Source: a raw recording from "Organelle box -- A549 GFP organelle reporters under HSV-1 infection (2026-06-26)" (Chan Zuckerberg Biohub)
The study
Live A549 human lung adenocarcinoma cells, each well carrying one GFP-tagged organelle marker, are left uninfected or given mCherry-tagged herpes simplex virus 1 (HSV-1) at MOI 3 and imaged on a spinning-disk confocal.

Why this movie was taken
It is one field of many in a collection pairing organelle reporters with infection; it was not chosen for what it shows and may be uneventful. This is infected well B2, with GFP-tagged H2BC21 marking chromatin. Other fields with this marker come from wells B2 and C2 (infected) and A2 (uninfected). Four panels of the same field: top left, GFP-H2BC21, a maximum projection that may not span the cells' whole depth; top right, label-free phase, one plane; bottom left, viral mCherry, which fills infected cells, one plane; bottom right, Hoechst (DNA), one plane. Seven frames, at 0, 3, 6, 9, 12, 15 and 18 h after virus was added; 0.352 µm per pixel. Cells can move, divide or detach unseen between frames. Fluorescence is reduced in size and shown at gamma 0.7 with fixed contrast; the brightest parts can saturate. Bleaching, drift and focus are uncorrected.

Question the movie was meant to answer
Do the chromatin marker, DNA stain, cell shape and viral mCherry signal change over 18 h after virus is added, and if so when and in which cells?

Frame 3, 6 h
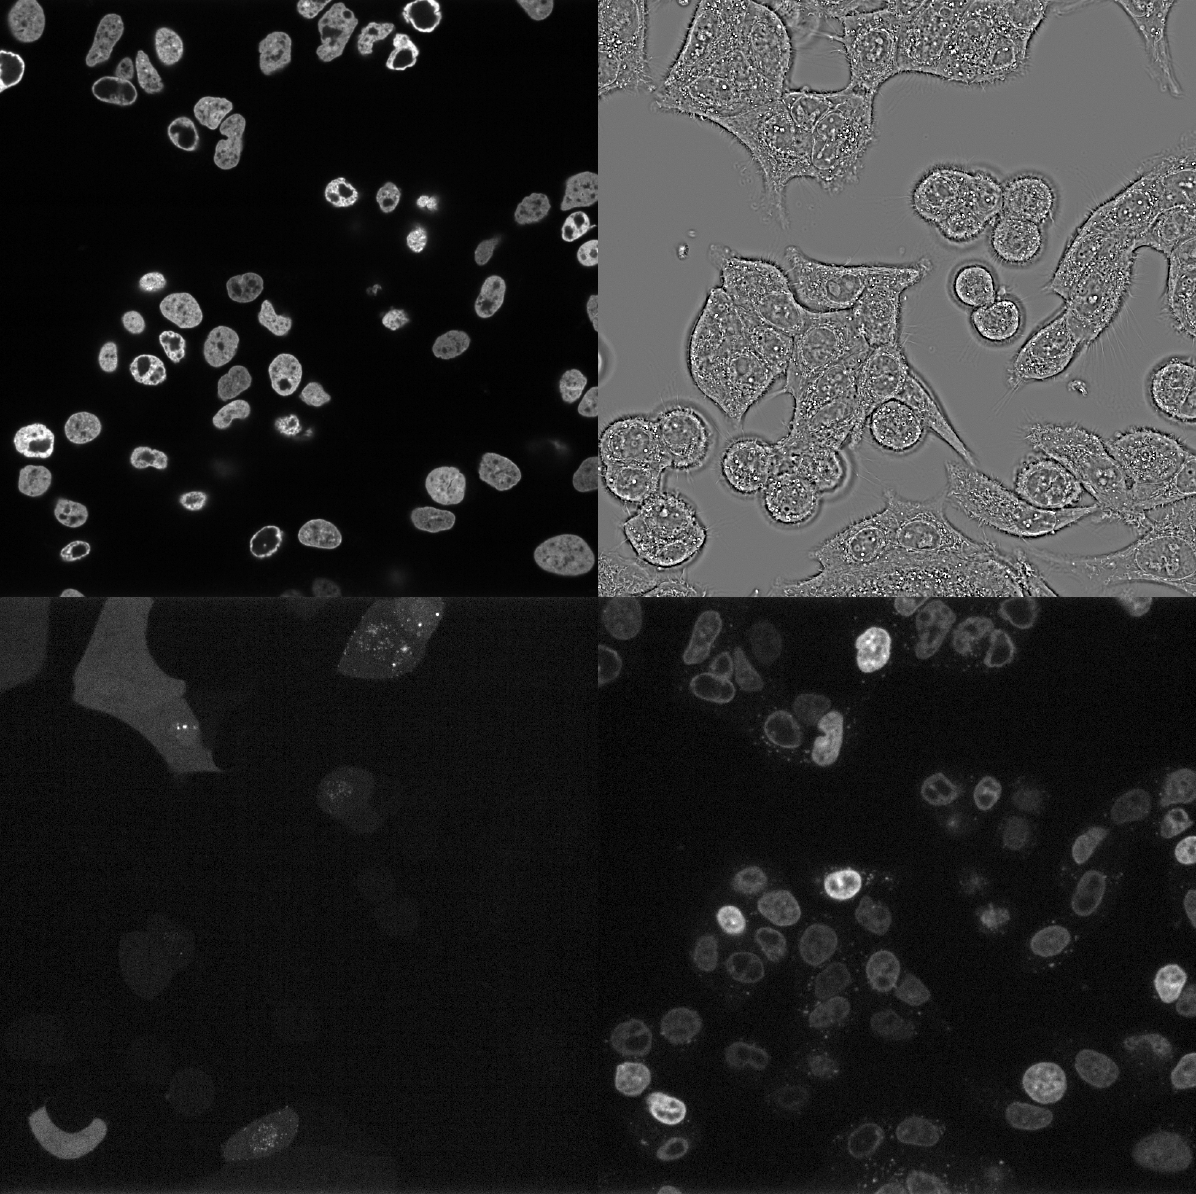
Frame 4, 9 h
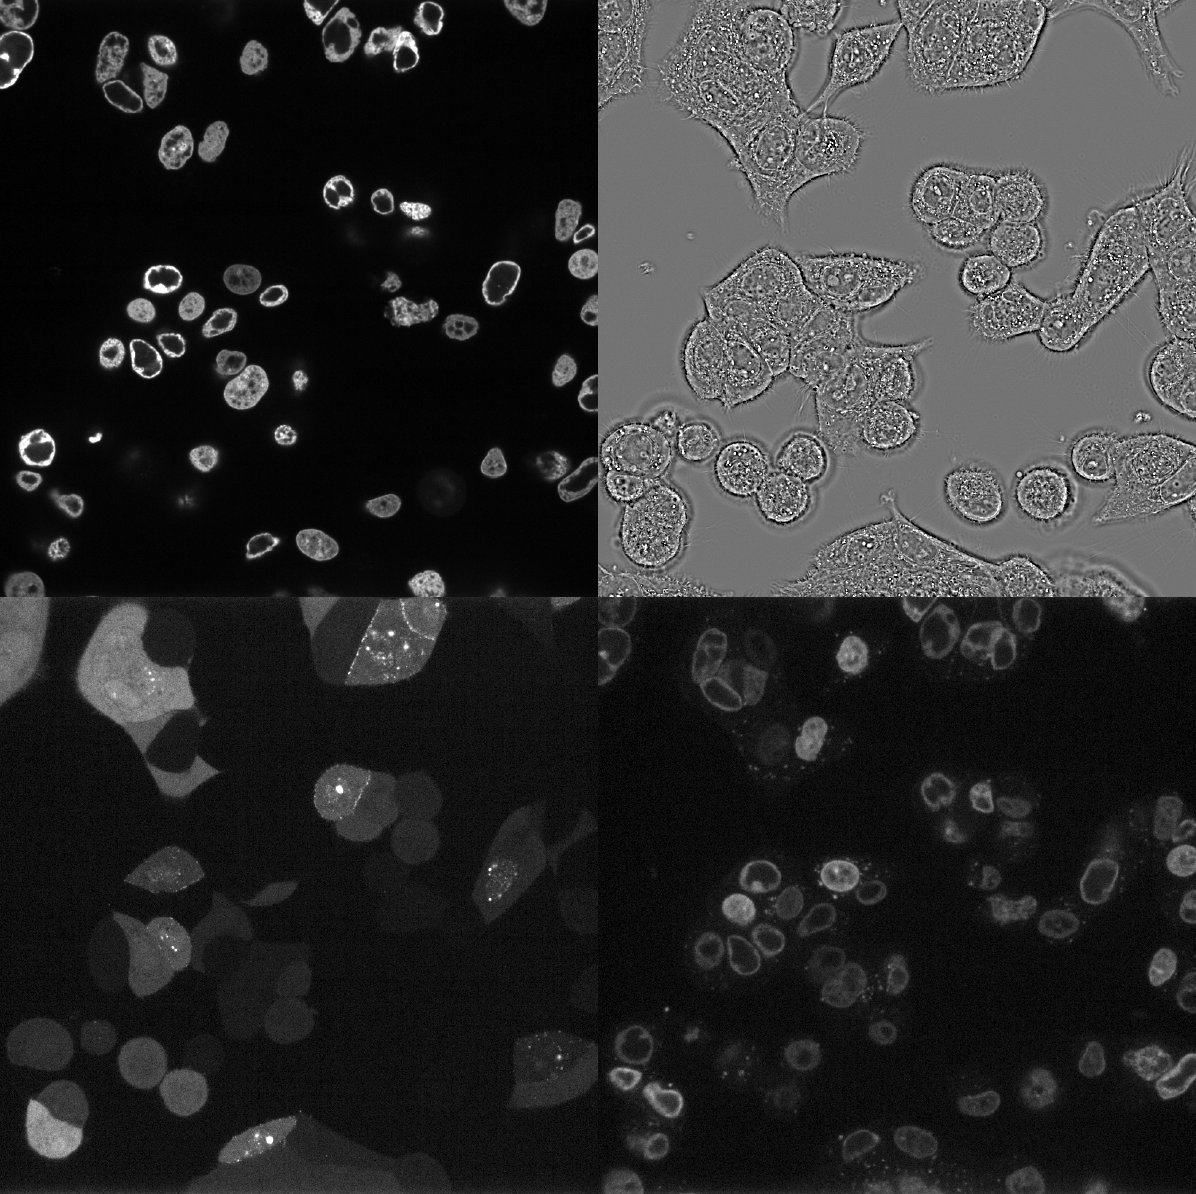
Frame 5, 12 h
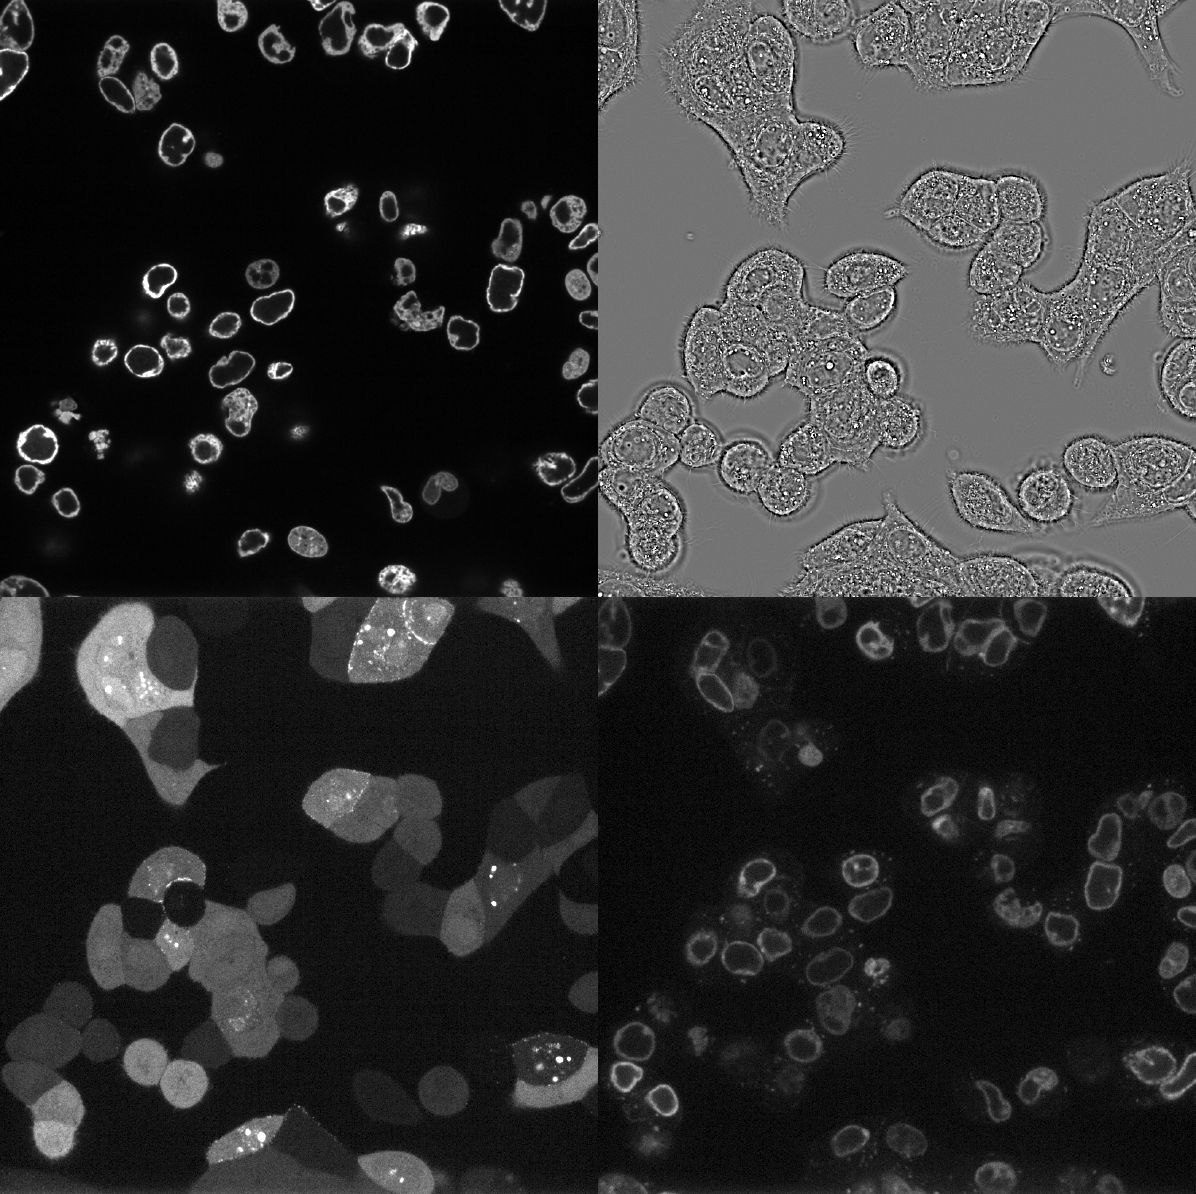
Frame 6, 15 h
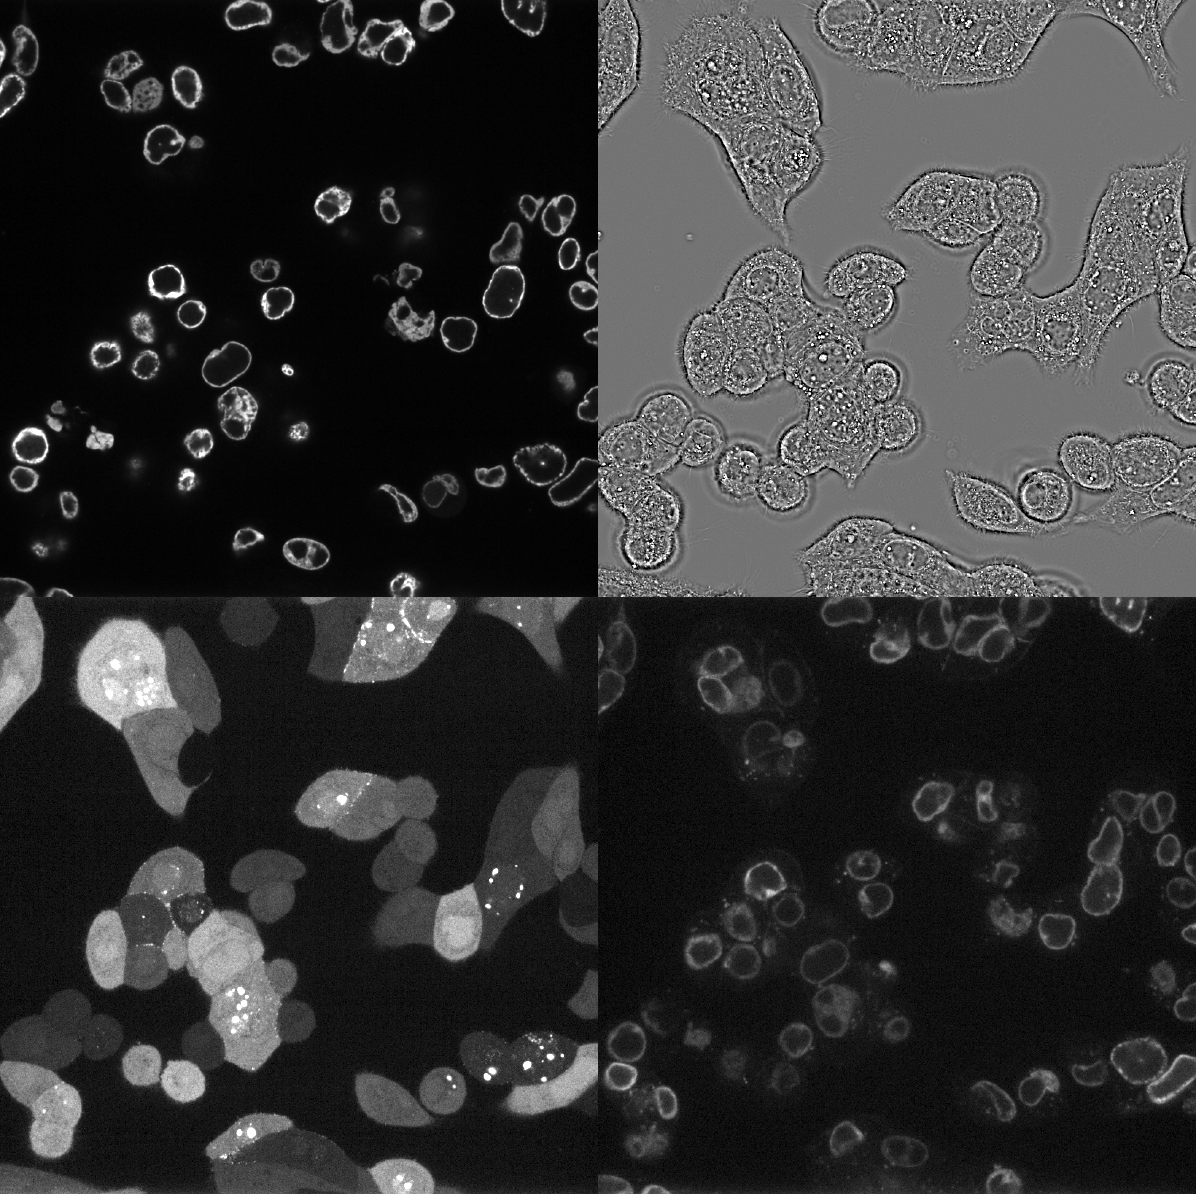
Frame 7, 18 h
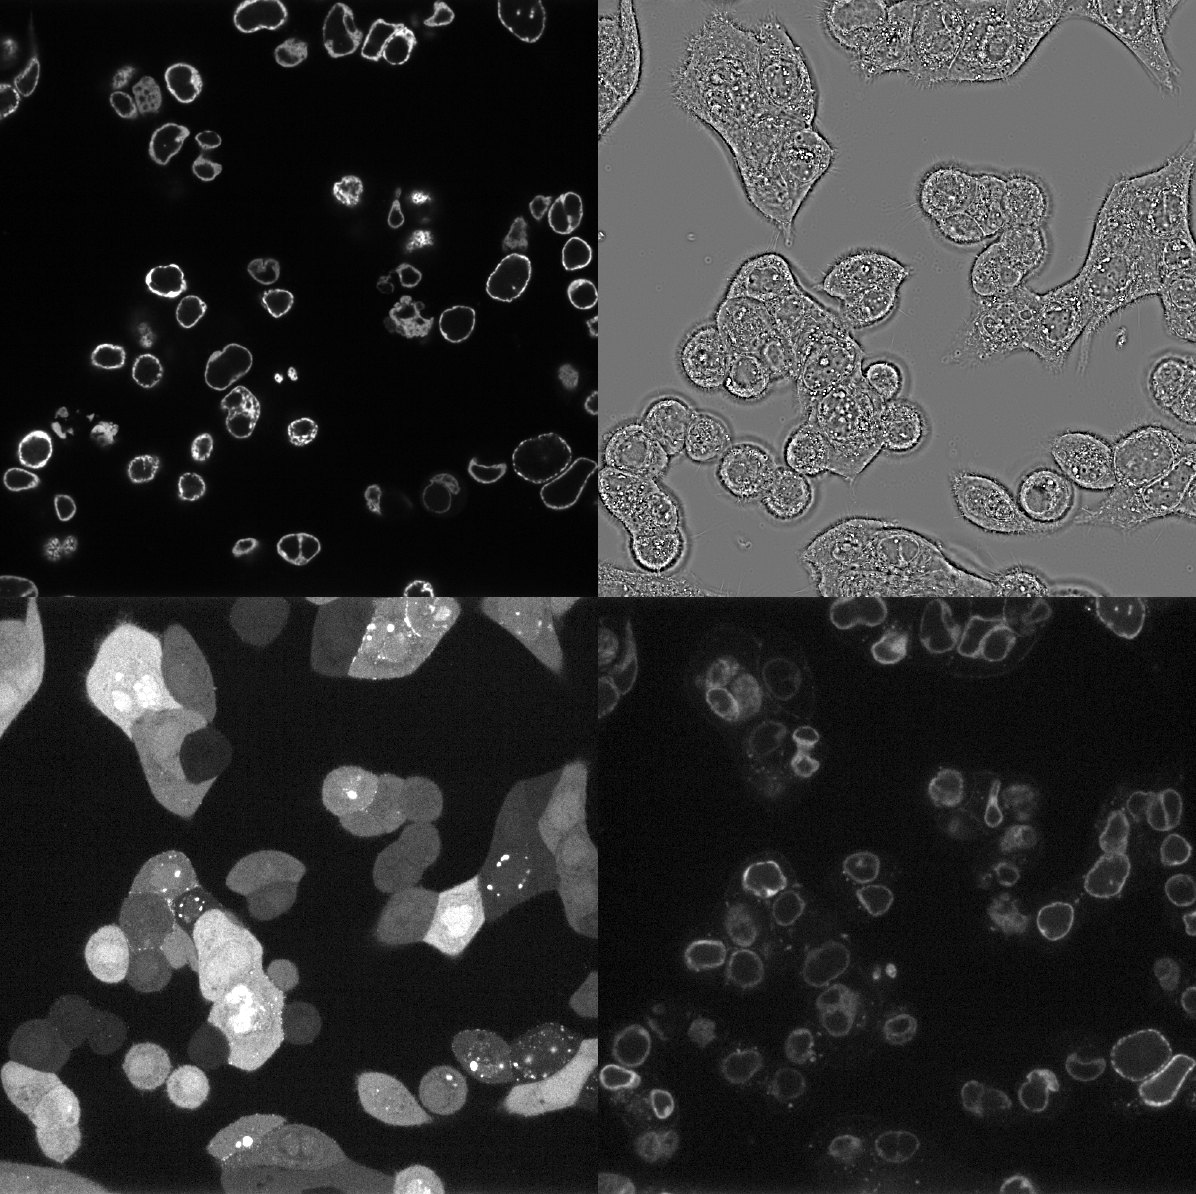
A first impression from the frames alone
Viral mCherry takes two forms: smooth fill in some cells, bright bodies over a dim fill in others. Seen: the top cell and right-hand punctate cell carry bright puncta as soon as their mCherry is clear (6 h and 9 h) and keep them to 18 h over a modest diffuse signal. Several neighbours become equally or more brightly diffuse with few or no bodies, including the bright right-hand cell beside the punctate one. Body formation therefore does not simply follow total reporter or time since onset. The upper-left and lower central cells do combine a bright fill with bodies, so the classes are not exclusive. Inference: cells may differ in a partner the reporter collects with (capsid or late protein, replication compartments), or genomes with different reporter behaviour may coexist in the stock. Cell thickness and the single focal plane are the main ordinary explanations.

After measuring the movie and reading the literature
Virus's red label: smooth or clumped by cell
In cells infected with a red-labelled herpes virus, the red protein forms bright bodies or dots in 46 of 158 measured cell areas at 12 h and 34 of 155 at 18 h, including beside smooth neighbours, and neither brightness nor time since red appeared clearly explains which cells do so.

Tests that could not be run come first. The claim of two virus types needs the construct, capsid staining and plaque-purified virus; the claim that smooth cells lack bodies needs z-stacks. None exists here. The test for a lasting class came out unproven: among tracks of at least three frames that began dim, 4 of 11 punctate ones ended punctate and 5 of 38 smooth ones did (p=0.18).

What is seen is still clear. Herpes capsids are built in the nucleus and leave at the cell edge. In the main field some cells carry compact nuclear-located bodies and fine edge dots from 6-9 h, while others fill evenly. Over four infected fields in two wells, 46 of 158 regions were punctate at 12 h and 34 of 155 at 18 h. The one uninfected field opened shows no cell-like red. In the best pair, two touching cells light up together at 9 h; one forms bodies over a dim fill, the other becomes five times more diffusely bright with almost none.

Does the pattern follow brightness or age? Rank correlations are near zero, also in the 218 dim region-frames where absence can be tested. Against this, the punctate share rises from 23/118 at onset to 5/15 after 9 h. A weak age effect is therefore open. Over single 3 h steps the class is usually kept (odds ratios 12-21), but not demonstrably longer. Many regions are intermediate and a two-class fit is only weakly preferred.

Could the imaging make this? Partly. mCherry is one plane, gamma-compressed and saturating; injected spots vanish in bright fill, which can turn a punctate cell 'smooth'. Of 46 punctate regions at 12 h only 13 touch a dim, spot-free neighbour. But 79 of 151 dim region-frames are spot-free where injection is mostly detected, so optics is unlikely to be everything.

The bodies resemble VP26-fusion aggregates: large ones lie in the nuclear outline in 24/26, 39/51 and 29/37 cases. This is inference; the record names no construct. Chromatin marginalisation does not differ significantly between classes, so no general early stall is seen, but a late block is open.

Cause: variation among cells with one genome is now my first choice (0.55); a mixed stock has 0.25, with plaque-level precedent in a related virus (PMC4664988). Nearest known work is PMC3432071, which describes nuclear VP26 aggregates and per-cell classes. What is left is live, onset-matched neighbours that differ, and a caution that mean mCherry here mixes diffuse and clumped label.

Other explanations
1. Single plane, thickness or masking by bright fill as the whole cause: about 0.15, and certainly a contributor. For: above diffuse 0.2 injected spots are lost, and 7 of 11 tracks go from punctate to smooth, as masking predicts; nuclei are larger in punctate regions at 12 h (1058 vs 772 px, p=0.03; not at the other times), compatible with flatter cells. Against: spot-free regions are common in dim cells (79 of 151 region-frames at 0.03-0.1), where injection is mostly detected.
2. One curve with time since onset. Not excluded: rho near zero, but punctate share drifts from 0.19 to 0.33 with age.
3. One curve with total mCherry. Disfavoured in dim cells (rho not significant at every frame); untestable in bright ones.
4. Smooth cells stalled early. H2B marginalisation does not differ significantly: 24/30 punctate vs 29/45 smooth at 12 h (p=0.20), 17/21 vs 49/58 at 18 h (p=0.74). Small samples, and marginalisation does not report capsid assembly, so a late block remains open.
5. Replication compartments. Less likely: compact, few per nucleus; tagged VP26 aggregates were distinct from replication compartments in PMC3432071. No ICP8 stain here.
6. Bleed-through or autofluorescence. No cell-like mCherry in the uninfected field.

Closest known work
Nearest: PMC3432071 (opened in parts). HSV-1 with FP-tagged VP26: nuclear aggregates and single cytoplasmic capsids, cells scored none/single/grainy/aggregate over time, depending on tag, cell type and stage. Same: nuclear bodies and a cell-to-cell mix. Differs: known constructs, fixed cells for the counts, no live onset-matched smooth-fill neighbours; mRFP-VP26 aggregated least.
PMC4664988 (opened in parts): review; VP26-fusion aggregates, mixed plaque phenotypes in PRV VP26 fusions, recombination of FP cassettes in HSV-1. Differs: plaque level.
PMC10901367 (opened in parts): HSV-1 with CMV-eYFP and mCherry-VP26; heterogeneous timing of late signal; no fill/puncta split in the passages read.
PMC7948757 (opened in parts): stage classes at MOI 3 from reporter location; there the pattern follows stage.
PMC9241892 (opened in parts): mRFP-VP26 capsids at the cell periphery; stocks checked for fluorescence fidelity.
PMC5138200, PMC5977213: abstracts only, few genomes start expression per cell; FP-marked genomes recombine.
Left as new: only live, onset-matched smooth and punctate neighbours in A549, cause unknown.

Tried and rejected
Went against the reading: long-track persistence (4/7/5/33, p=0.18), upward age drift, weak mixture fit, power loss in bright cells, and few punctate regions touching a testable smooth one (13 of 46 at 12 h, 4 of 34 at 18 h). I withdrew from the first draft the claim that the class tends to be kept, beyond a 3 h step. First segmentation missed round cells; the redo still merges and splits cells. Could not be run: z-stacks, capsid or ICP8 stain, construct identification, plaque-purified virus. Not opened: the other five listed uninfected movies.

